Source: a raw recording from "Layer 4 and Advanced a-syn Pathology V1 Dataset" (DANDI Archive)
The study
Alpha-synuclein preformed fibrils, which seed Lewy-like aggregates, were injected into mouse primary visual cortex (V1), and neuronal calcium was imaged there in living mice months later. The files do not say which mice got fibrils and which, if any, were controls.

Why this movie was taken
It is one of many runs collected to follow V1 activity after injection; nobody chose it for what it shows. It is a spontaneous activity run in live Scnn1a-Cre:GCaMP8s mouse 1101, 3 months after injection; other runs used visual stimulation. Two-photon imaging of GCaMP8s, a calcium indicator mainly in layer 4 excitatory neurons, which brightens when they fire and does not label aggregates. Left: fluorescence, fixed contrast. Right: same field, rise above each pixel's 30th percentile in this clip (dF/F), black 0% to white +94%, with extra smoothing and dim pixels damped; fine speckle is noise and embossed edges are tissue motion. The clip is an excerpt, 0 to 59.6 s, 150 frames 0.4 s apart, each averaging 4 raw frames (10 Hz), so faster changes are blurred. Frames were rigidly aligned; bleaching was not corrected. Scale not recorded; the picture may be rotated or mirrored.

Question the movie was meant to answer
What calcium activity, if any, do labelled V1 neurons show during a spontaneous run, and where, when and how coordinated is it?

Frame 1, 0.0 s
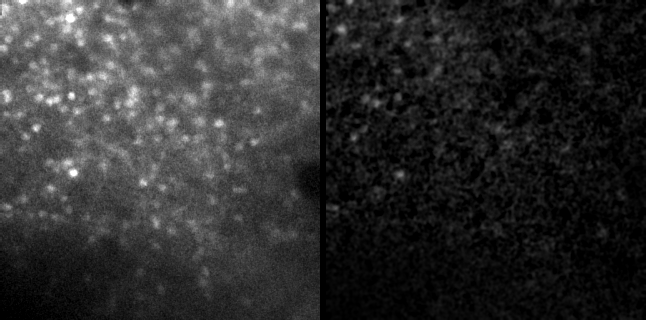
The labelled cells are mainly layer 4 excitatory neurons of mouse V1, which receive thalamic visual input, excite one another and pass activity on to layer 2/3, while local inhibitory neurons, unlabelled here, restrain them. When one fires, calcium enters through voltage-gated channels and GCaMP8s brightens, then fades over a few tenths of a second or longer as calcium is cleared. With no stimulus presented, firing should reflect ongoing thalamic and cortical drive and the animal's behavioural state. The run asks how often these cells fire and whether they fire together, in a cortex where fibril-seeded alpha-synuclein may have altered synapses and excitability; this mouse's treatment is unknown.

The network starts near its quiet level. Dozens of somata are visible, densest in one part of the field, yet only a handful there rise modestly above baseline, including a close group of two or three and a separate bright cell, probably after recent spikes. Most neighbours and the surrounding neuropil stay near baseline, so no population-wide event is under way. Resting brightness alone does not show firing, since it also depends on indicator expression and focus. The dim band and the dark patch at one edge are probably vessel shadow or poorly labelled tissue, so silence there is uninformative.

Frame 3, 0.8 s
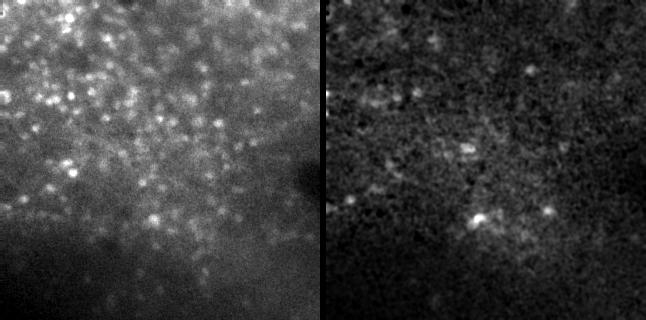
A brief burst now recruits a scattered subset of the layer 4 cells. The few cells active at the start had mostly faded by 0.4 s, as expected if calcium was being cleared after earlier spikes. Then, within a single 0.4 s frame, several separated neurons brighten together. The strongest is a soma, or two touching ones, near the border of the dim region, and it also brightens clearly in raw fluorescence, so this is probably a real calcium transient. Another cell off to one side of it, a close pair deeper in the labelled area and a few weaker cells join in.

The surrounding neuropil lifts slightly too, most clearly around the strongest cell. This probably reflects calcium in many dendrites and axons sharing a thalamic or recurrent cortical input, though a small focus shift could add to the diffuse part. Most somata stay near baseline, so recruitment is sparse. At this sampling, the cells' firing order cannot be resolved.

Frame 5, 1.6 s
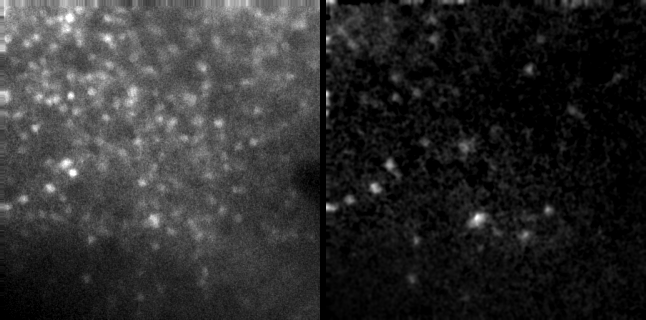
The burst turns over rather than spreading: a second set of layer 4 neurons joins while the first is still active, then the shared drive wanes. By 1.2 s a loose row of cells on the far side of the labelled area brightens, as does a cell near the dim-region border, while the strongest soma stays high. Its persistence suggests either continued spiking or slow calcium clearance after several spikes. By 1.6 s it and the close pair deeper in the labelled area are fading, but the later row remains clearly raised.

The neuropil falls back between 1.2 and 1.6 s, consistent with less synaptic and axonal activity across the local network. However, the field shifted at 1.6 s, probably because the brain moved, so a focus change could contribute to that drop. It could also explain two faint cells appearing in the dim region, which do show that it contains some labelled neurons. Recruitment is therefore loosely clustered in time, not synchronous, and most somata stay quiet.

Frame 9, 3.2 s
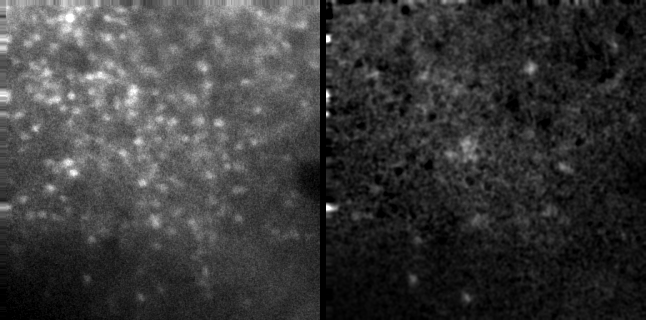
The burst ends, and the layer 4 network returns to near its quiet level before a different, diffuse rise appears. From 1.6 to 2.4 s the far row of cells fades almost completely. The strongest soma declines more gradually, leaving only a weak signal by 2.8 s. With no new cells strongly recruited, spiking has probably slowed or stopped while pumps and exchangers clear calcium. The neuropil is also low, so shared synaptic drive has probably eased.

Then, within one frame at 3.2 s, the neuropil brightens by about 17% across nearly the whole labelled area, with a central cluster and one separate cell standing out modestly. A broad input wave reaching many dendrites and axons could do this. The tissue is moving: small spots drop below baseline and faint cells in the dim region stand out again. However, the field was displaced by a similar amount through the preceding lull, when the neuropil was low, so displacement alone is a poor explanation. Animal movement could cause both the shift and real arousal-related activity. The neuropil rise is therefore probably neural, but few somata follow it.

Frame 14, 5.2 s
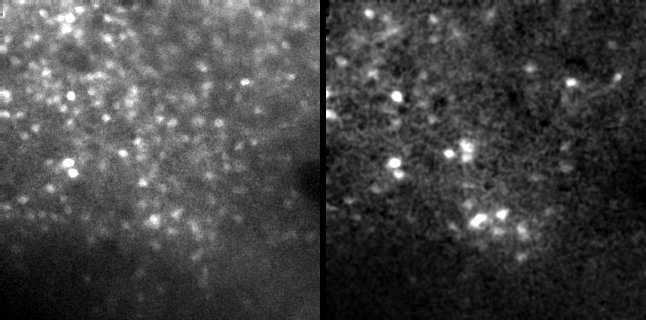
The layer 4 network fires in two successive waves, in mostly different cells. By 3.6 s the central cluster that was faint at 3.2 s brightens sharply, along with a separate soma well away from it, so that cluster was probably starting a real transient, although the diffuse rise remains ambiguous. These cells strengthen by 4.0 s, a soma touching the separate one joins by 4.4 s, and most stay raised to 5.2 s. Repeated spiking probably sustains calcium this long, since GCaMP8s decays faster after isolated spikes. Meanwhile the neuropil falls by 4.8 s, so these few cells outlast the wider drive.

At 5.2 s a new input probably arrives: a group near the dim-region border and several distant somata brighten within one frame, with a renewed neuropil lift. The strongest also brighten in raw fluorescence, so tissue movement alone is unlikely to explain them. Nearby cells may share inputs or excite each other, but most somata remain quiet.

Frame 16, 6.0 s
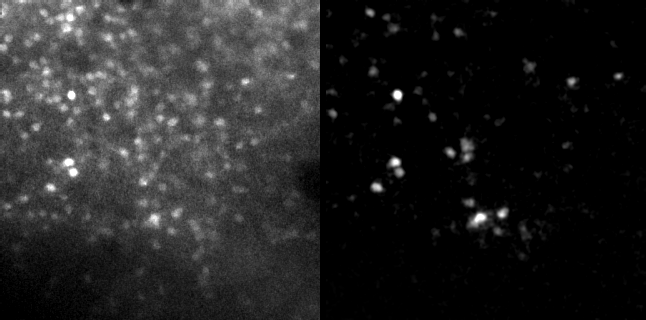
The second wave recruits a few more layer 4 neurons, then begins to wane. At 5.6 s a soma beside the touching pair fires strongly, only modestly raised one frame earlier and now clearly brighter in raw fluorescence too. A cell next to the border group and another farther into the labelled area also join. Being one frame later than their neighbours fits either recurrent excitation or a shared input reaching these cells later, which this sampling cannot separate.

By 6.0 s the central cluster and the distant somata are fading in both views, so calcium is probably being cleared as their spiking slows. An isolated soma, the touching pair and the core of the border group stay high, suggesting continued spiking or larger calcium loads.

The diffuse signal falls by about a fifth within one frame, and by about 15% in the dim region. Quiet somata keep their sharpness and their contrast with the surround as it changes, which a change in laser light or focus would not allow. Neuropil calcium has therefore probably dropped across the field; in V1 layer 2/3, neuropil fluctuations are likewise coherent over at least 200 µm [PMC5519560]. The lost haze also exaggerates the somatic fading.

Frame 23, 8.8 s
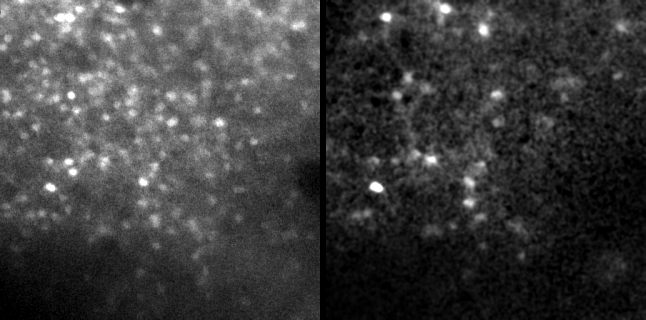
The second wave dies away over about a second, and then a third wave recruits largely different layer 4 neurons. From 6.0 to 7.2 s the central cluster and border group fade, while the isolated soma stays high and the touching pair declines slowly, so these cells probably kept spiking or carried larger calcium loads. The soma beside the pair dips at 6.4 s, is recovering by 6.8 s and exceeds its earlier level by 8.0 s, so it probably fired a second bout rather than clearing slowly.

From 8.0 s a new cell near the pair and a short column toward the dim-region border strengthen. By 8.8 s, three somata on the far side of the labelled area are bright in both views, two of them rising within the last frame, while the isolated soma finally fades.

The neuropil rises progressively from 8.0 to 8.8 s, by about 15% in labelled tissue and 9% in the dim region, consistent with growing shared input. The field is displaced by less than half a pixel, so movement contributes little. The discrete somatic rises remain the clearest evidence of firing.

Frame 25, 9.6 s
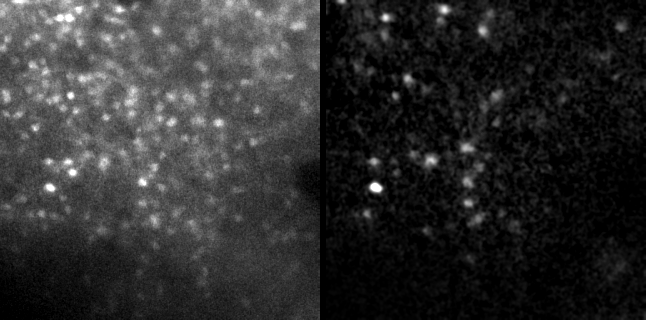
The third wave passes its peak, although one layer 4 neuron joins late. The three somata on the far side of the labelled area dim by 9.6 s but remain raised, as expected if spiking is slowing and calcium is being cleared. At the end of the short column away from the dim region, a soma near its surround's level at 8.8 s rises at 9.2 s and stands out clearly by 9.6 s, as its column neighbours hold or weaken. This fits a late response to shared input or local excitation.

The soma beside the touching pair stays at the display ceiling, so it probably keeps spiking or retains a large calcium load, though a further rise or fall would be hidden.

The neuropil changes little by 9.2 s, then drops by about 13% within one frame, with a matching 12% in the dim region and no change in how sharp the somata are. Out-of-focus neuropil probably supplies much of the dim region's light, so shared drive has probably eased across the field.

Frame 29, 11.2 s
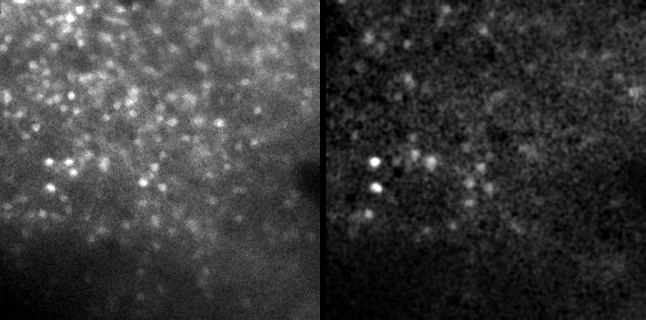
The third wave ends, but a small part of the layer 4 network keeps firing. The far-side somata and most of the column fade from 10.0 s, and the cell that joined late has lost about half its signal by 10.4 s, so its spiking was probably brief. Meanwhile a soma close to the persistently bright one, only modestly raised before, strengthens at 10.4 s and reaches the display ceiling by 10.8 s, brightening in raw fluorescence too. It is probably firing a new bout while the rest quiets, so local excitation or an input private to these neighbours is plausible, though their proximity alone does not show a connection.

Two small somata beside the column rise from 10.4–10.8 s and are stronger at 11.2 s, when another appears near the field's edge. The neuropil falls at 10.0 s, recovers, then lifts broadly at 11.2 s, possibly as a new shared input arrives. The field holds still from 10.4 to 11.2 s, so these weaker somatic rises are more likely real firing than movement.

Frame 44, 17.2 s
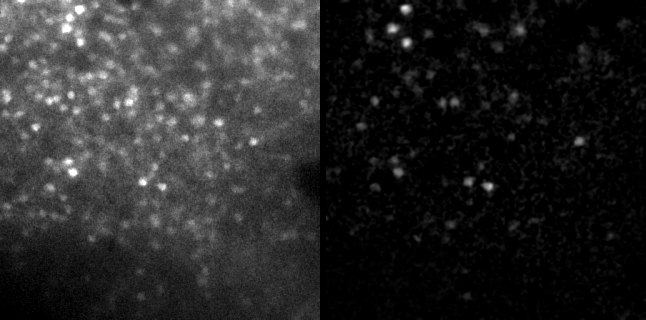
Activity in layer 4 passes from the two persistently bright neurons to a neighbouring trio, then to a distant group. The bright two fade between 12.0 and 13.2 s and are weak by 17.2 s, so their spiking has probably slowed. Meanwhile, three adjacent somata near the dim-region border, faint to moderate at 11.2 s, build over several seconds; they peak in turn at about 14.0, 15.2 and 16.0 s before fading. So slow a climb suggests calcium summing over repeated spikes rather than one brief input, and the staggered peaks argue against strict synchrony.

One soma of the touching pair sits below baseline until 16.4 s, then brightens by 17.2 s. Its frequent activity probably raised its percentile baseline, so the dip marks a pause, not necessarily active inhibition. Far from the border, two somata active since about 11.6 and 13 s are joined by a third at 16.8 s, as an isolated soma elsewhere rises too.

The diffuse signal drops by about 13% in both labelled and dim tissue by 17.2 s. Neuropil activity has probably fallen across the field while these few somata stay raised.

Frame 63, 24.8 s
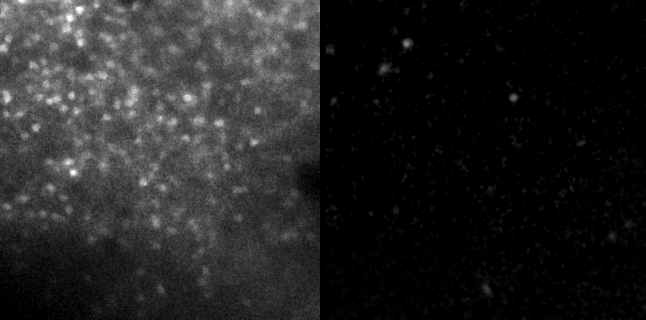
The layer 4 network recruits one more scattered group, then sinks to its quietest level since the early lulls. As two of the distant trio and the pair near the dim-region border fade, three widely separated somata strengthen between 18.4 and 19.6 s, two from near baseline and one already faintly active. The clearest also brighten in raw fluorescence, so these are probably real spike bursts. Their spacing fits a shared input reaching selected cells better than spread between neighbours, though the frames cannot trace connections.

Decay differs by cell. One of the three is weak by 22.4 s. Another fades, then fires a second burst at 21.6–22.0 s. The third and one member of the trio stay raised throughout, probably through continued spiking. A few cells along the dim-region border flash briefly at 22.8 s. The active soma of the touching pair wanes from 18.4 s onward.

By 23.6 s the neuropil has dropped about 13% in 0.8 s, again in dim tissue as well, and few somata remain raised, so this is probably a real lull in drive. A spot in the dim region flickers at 21.2–22.0 s and again from 24.0 s, and another spot appears at 24.8 s; the field is nearly still, so both may be firing, though weakly.

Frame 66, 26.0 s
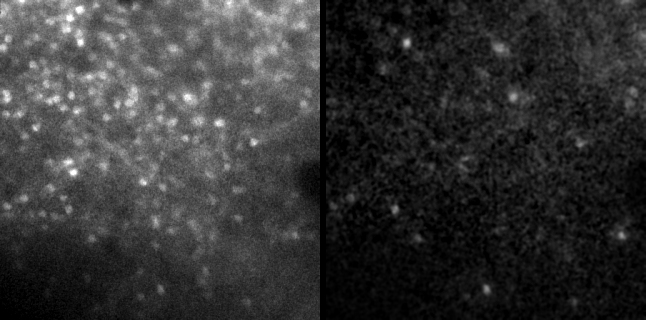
The layer 4 network leaves its lull as a new sparse wave builds over about a second. One soma on the side near the dark patch rises sharply at 25.6 s and is already weaker by 26.0 s, which fits a short spike burst. Within that last frame several widely separated neurons join: one deep in the labelled area, an adjacent pair near the field's edge and another beyond the dark patch. The clearest of these brighten in raw fluorescence too, so real firing is likely. A long-active soma strengthens again, probably through renewed spiking, while one holdover flares at 25.2 s and then fades.

The diffuse signal climbs stepwise, by about 18% since 24.8 s, with an extra lift in neuropil near the pair. Somata keep their sharpness, so growing shared input is a likelier cause than focus.

The dim-region spot doubles in strength by 25.6 s and holds at 26.0 s while the field stays nearly still, so a labelled neuron there is probably firing.

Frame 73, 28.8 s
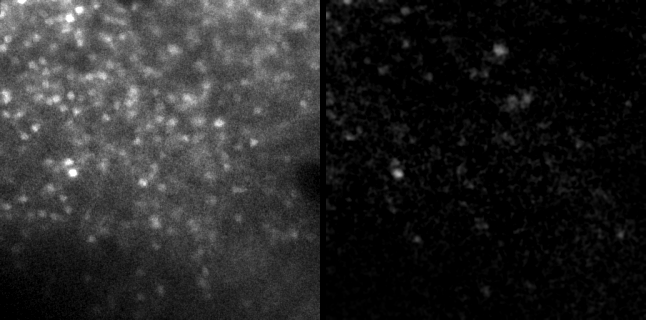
The wave that began near 25.6 s does not spread through layer 4. It hands over from one small set of neurons to another, then narrows to a few sustained cells. A soma at the dim-region border brightens at 26.4 s, and another near it peaks at 26.8 s and is already weaker at 27.2 s, consistent with short spike bursts. Several cells deeper in the labelled area rise modestly at 26.8–27.2 s with a neuropil lift, so they probably share input, while the early leader near them fades.

By 28.0 s that drive has eased, yet one soma of a touching pair, weakly raised before, fires strongly at 28.4 s, also brightening in raw fluorescence, and stays high to 28.8 s. A deep soma active since 26.0 s strengthens again by 28.0 s and only partly fades, suggesting renewed spiking.

The dim-region spot loses about half its signal at 26.4 s and lingers weakly, as a neighbouring spot appears during a half-pixel shift, so movement may add to that change. The neuropil falls only slightly at 28.8 s, about equally in labelled and dim tissue, consistent with drive easing field-wide.

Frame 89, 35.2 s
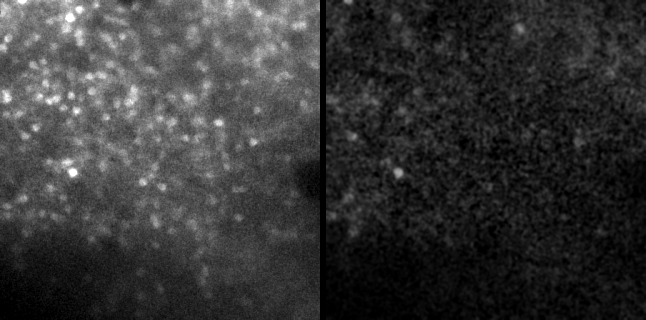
The layer 4 network sinks into another lull, then a few neurons resume firing as a weak, broad rise appears. The active soma of the touching pair and the deep soma stay raised to 30.0 s, while the two-cell group near the deep soma is already fading. Both fade by 30.8 s and are near baseline by 32.0 s, as expected if spiking stopped and calcium was cleared. The neuropil is also at a low point at 30.8 s, in labelled and dim tissue alike, so shared drive has probably waned too.

One soma in the densest part, near the field's edge, is bright from 32.4 to 33.2 s and weaker by 34.0 s, fitting a short bout. The touching-pair soma recovers in raw fluorescence by 34.0 s and is strong by 35.2 s, so it probably fires in separate bouts. A smaller neighbour and a different deep soma are also raised at 35.2 s. The neuropil lift, strongest within labelled tissue, may reflect shared input, but few somata follow it.

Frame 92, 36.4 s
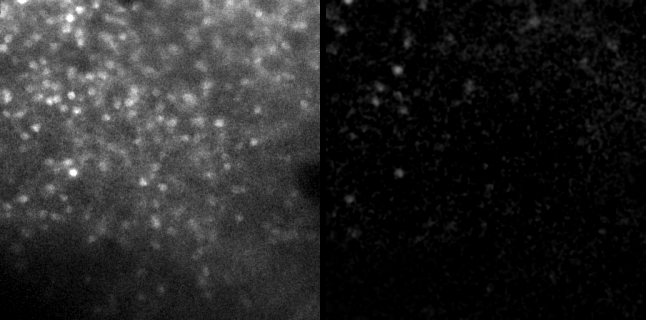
A small wave recruits a local group of layer 4 neurons in the densest part of the labelled area, then starts to wane. One soma there goes from near baseline to bright within one frame at 35.6 s, with weaker neighbours rising beside it and a broad neuropil lift. By 36.0 s at least three nearby somata are raised, one a frame later than the first, while a cell near the dim-region border peaks and brightens in raw fluorescence too. The lift fits shared input reaching these cells at slightly different times; local excitation could add to it, but the frames cannot separate the two.

The touching-pair soma dims from 36.0 s and the deep soma fades from 35.6 s, so their spiking has probably slowed. From 35.6 to 36.4 s the diffuse signal falls by about 16%, nearly as much in the dim region, while somata stay sharp. The neuropil drive has probably collapsed field-wide. The group remains visible above that drop, supporting real calcium transients.

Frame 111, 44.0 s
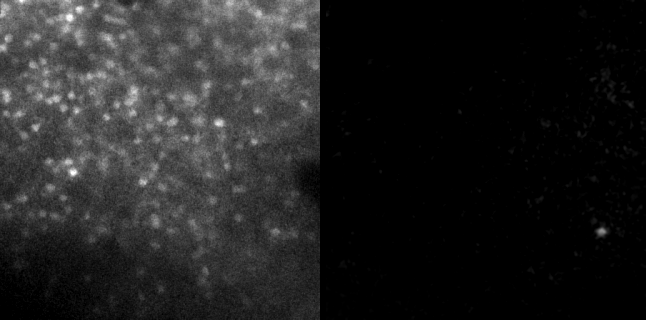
The layer 4 network quiets until one neuron stands almost alone. The local group fades first: by 37.6 s only its leading soma is clearly raised, and by 38.8 s that cell is weak too, as expected if spiking eased and calcium was cleared. A soma on the dark-patch side is modestly active at 38.8–40.0 s.

The diffuse signal then rises broadly at 40.0 s. By 41.6 s a few cells of the earlier group and neuropil near the dim-region border lift weakly, so shared input may be reaching many processes without driving most somata to fire strongly. A faint spot inside the dim region also peaks then and wanes by 42.8 s; the field is still, so brief firing is the likelier explanation.

Beyond the dark patch, a soma faint at 41.6 s is bright by 42.8 s and stays so at 44.0 s, brightening in raw fluorescence too. It is probably still spiking, driven by input its neighbours do not share. The neuropil falls about 11% between 43.2 and 44.0 s, in dim tissue as well, so the near-silence around it is probably a real low in field-wide drive.

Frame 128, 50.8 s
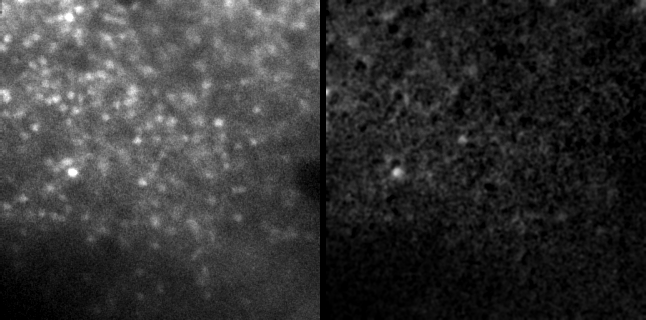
The long-active layer 4 neuron beyond the dark patch finally falls silent, and scattered cells take brief turns before a broad rise. That neuron stays bright to 47.2 s, far outlasting a single-spike GCaMP8s transient, so it probably kept spiking; by 48.4 s it is fading and by 49.6 s almost gone, as calcium is cleared. A neighbour is modestly raised at 46.4 s and weaker by 47.2 s, so any shared input was brief. A soma in the densest part is bright at 47.2 s and nearly gone by 48.4 s, fitting a short burst.

From 49.6 to 50.8 s the neuropil lifts, more in labelled tissue than in the dim region, and two separated somata brighten, the stronger clearly in raw fluorescence too. Renewed shared input could explain this. However, many small spots drop below baseline, one beside the strongest cell, so tissue movement inflates the rise and a population-wide event remains unproven.

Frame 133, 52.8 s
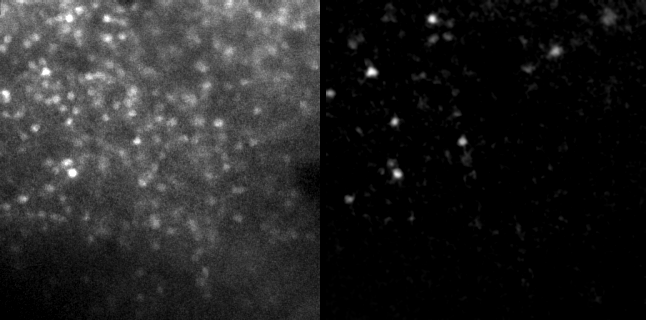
The broad rise at 50.8 s leads into a real but sparse wave, with layer 4 neurons joining one after another over about 1.6 s. At 51.2 s a soma near the edge of the densest part and another at the field's margin jump to bright, and a small cell near the dim-region border rises. A soma between them follows at 51.6 s, one in the densest part goes from faint to bright at 52.4 s, and two more diffuse spots appear on the far side. Several also brighten in raw fluorescence, so the input I left unproven at 50.8 s now looks more likely, though most somata stay quiet.

The two early leaders stay raised throughout, probably through repeated spiking, while the margin cell fades from 51.6 s. Such staggering over separated cells fits fluctuating shared input, perhaps with recurrent excitation, better than one synchronous volley.

The diffuse signal falls about 13% at 52.8 s, and nearly as much in dim tissue, with no loss of sharpness, so the shared neuropil drive has probably dropped. About ten somata remain raised, so their calcium clearly outlasts it.

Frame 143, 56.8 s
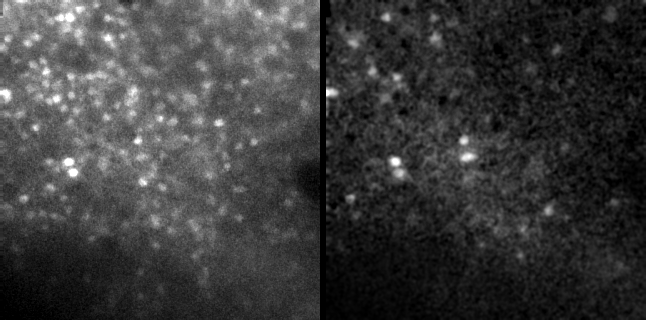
The wave dies out, a brief lull follows, and then layer 4 activity restarts in small local groups. By 54.0 s only weak traces of the earlier cells remain, as expected if spiking eased and calcium was cleared, although the near-absent diffuse signal exaggerates the quiet. At 54.8 s a loose column of somata lifts faintly with the surrounding neuropil, but the tissue shifts then and most of the column is gone by 55.6 s, so this is only tentative firing.

One soma in the densest part fires convincingly from 55.6 s, peaks at 56.0 s and is much weaker by 56.8 s, fitting a short burst. In the touching pair, the previously weaker partner rises at 56.0 s and is strong in both views by 56.8 s, while its neighbour also recovers. Two adjacent column cells brighten too, with a neuropil lift extending toward the dim-region border. Shared local input could drive both pairs, perhaps aided by recurrent excitation, yet most somata stay quiet.

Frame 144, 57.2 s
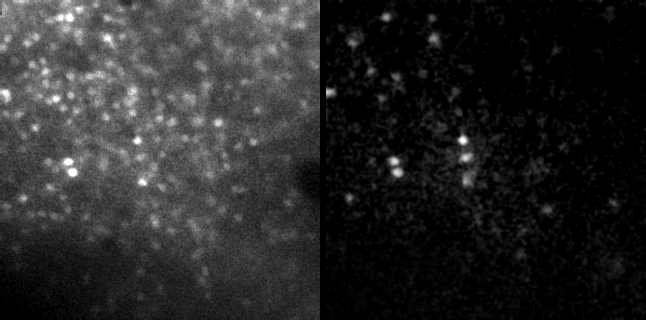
The two local layer 4 groups stay active, and each changes its balance of firing within one frame. In the touching pair, the partner that led at 56.8 s dims while its neighbour nearly holds its level, so by 57.2 s the two are almost equal. Because the surrounding haze falls at the same time, the neighbour's own calcium probably rose somewhat as the leader's spiking slowed. In the column toward the dim-region border, the first soma strengthens, the second weakens somewhat, and a third beyond it emerges as a broader, fainter patch over a soma visible in raw fluorescence. Shared input reaching these cells at slightly different times fits this, and local excitation could add to it. A small tissue shift makes the third cell's rise less certain.

The diffuse signal falls by about 13% across the labelled area and 10% in the dim region while the somata stay sharp, so the shared neuropil drive has probably dropped. The cells that hold or rise against this drop are therefore the better evidence of firing. Several somata in the densest part remain weakly raised, but no wider recruitment follows.

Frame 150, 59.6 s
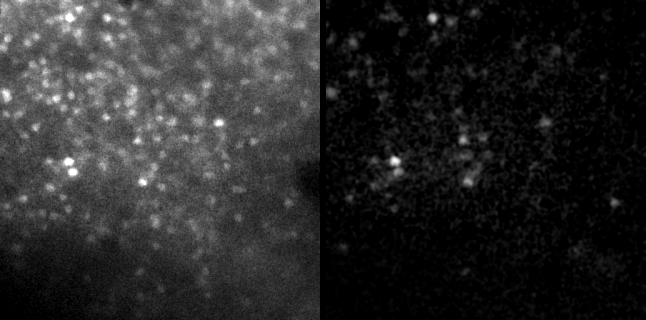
The layer 4 network lapses briefly, then fires again weakly as the run ends. The first column soma loses much of its signal within one frame at 57.6 s, and both cells of the touching pair fade to 58.4 s, as expected if spiking eased and calcium was cleared. The neuropil also sinks to a low at 58.4 s, in dim tissue as well, so shared drive has probably lapsed. One soma below the dark patch instead strengthens at 58.0 s and outlasts that drop, so it is probably firing.

Neuropil recovers from 58.8 s, and by 59.6 s one cell of the pair is strong again while its partner lags, so they do not fire in lockstep. The far column soma and one at the densest part's edge also strengthen, consistent with renewed shared input.

Over the minute, small, changing groups fired in staggered waves. Somatic onsets bunch together more than chance predicts, and neuropil rises and falls across the whole field, yet even the largest wave, at 5.2 s, raised only about a quarter of the cells that ever fired. Activity was far denser in the first 20 s, with about fifteen cells raised at a time, than later, with three or four. Without known treatment or a control, this pattern cannot be attributed to alpha-synuclein.

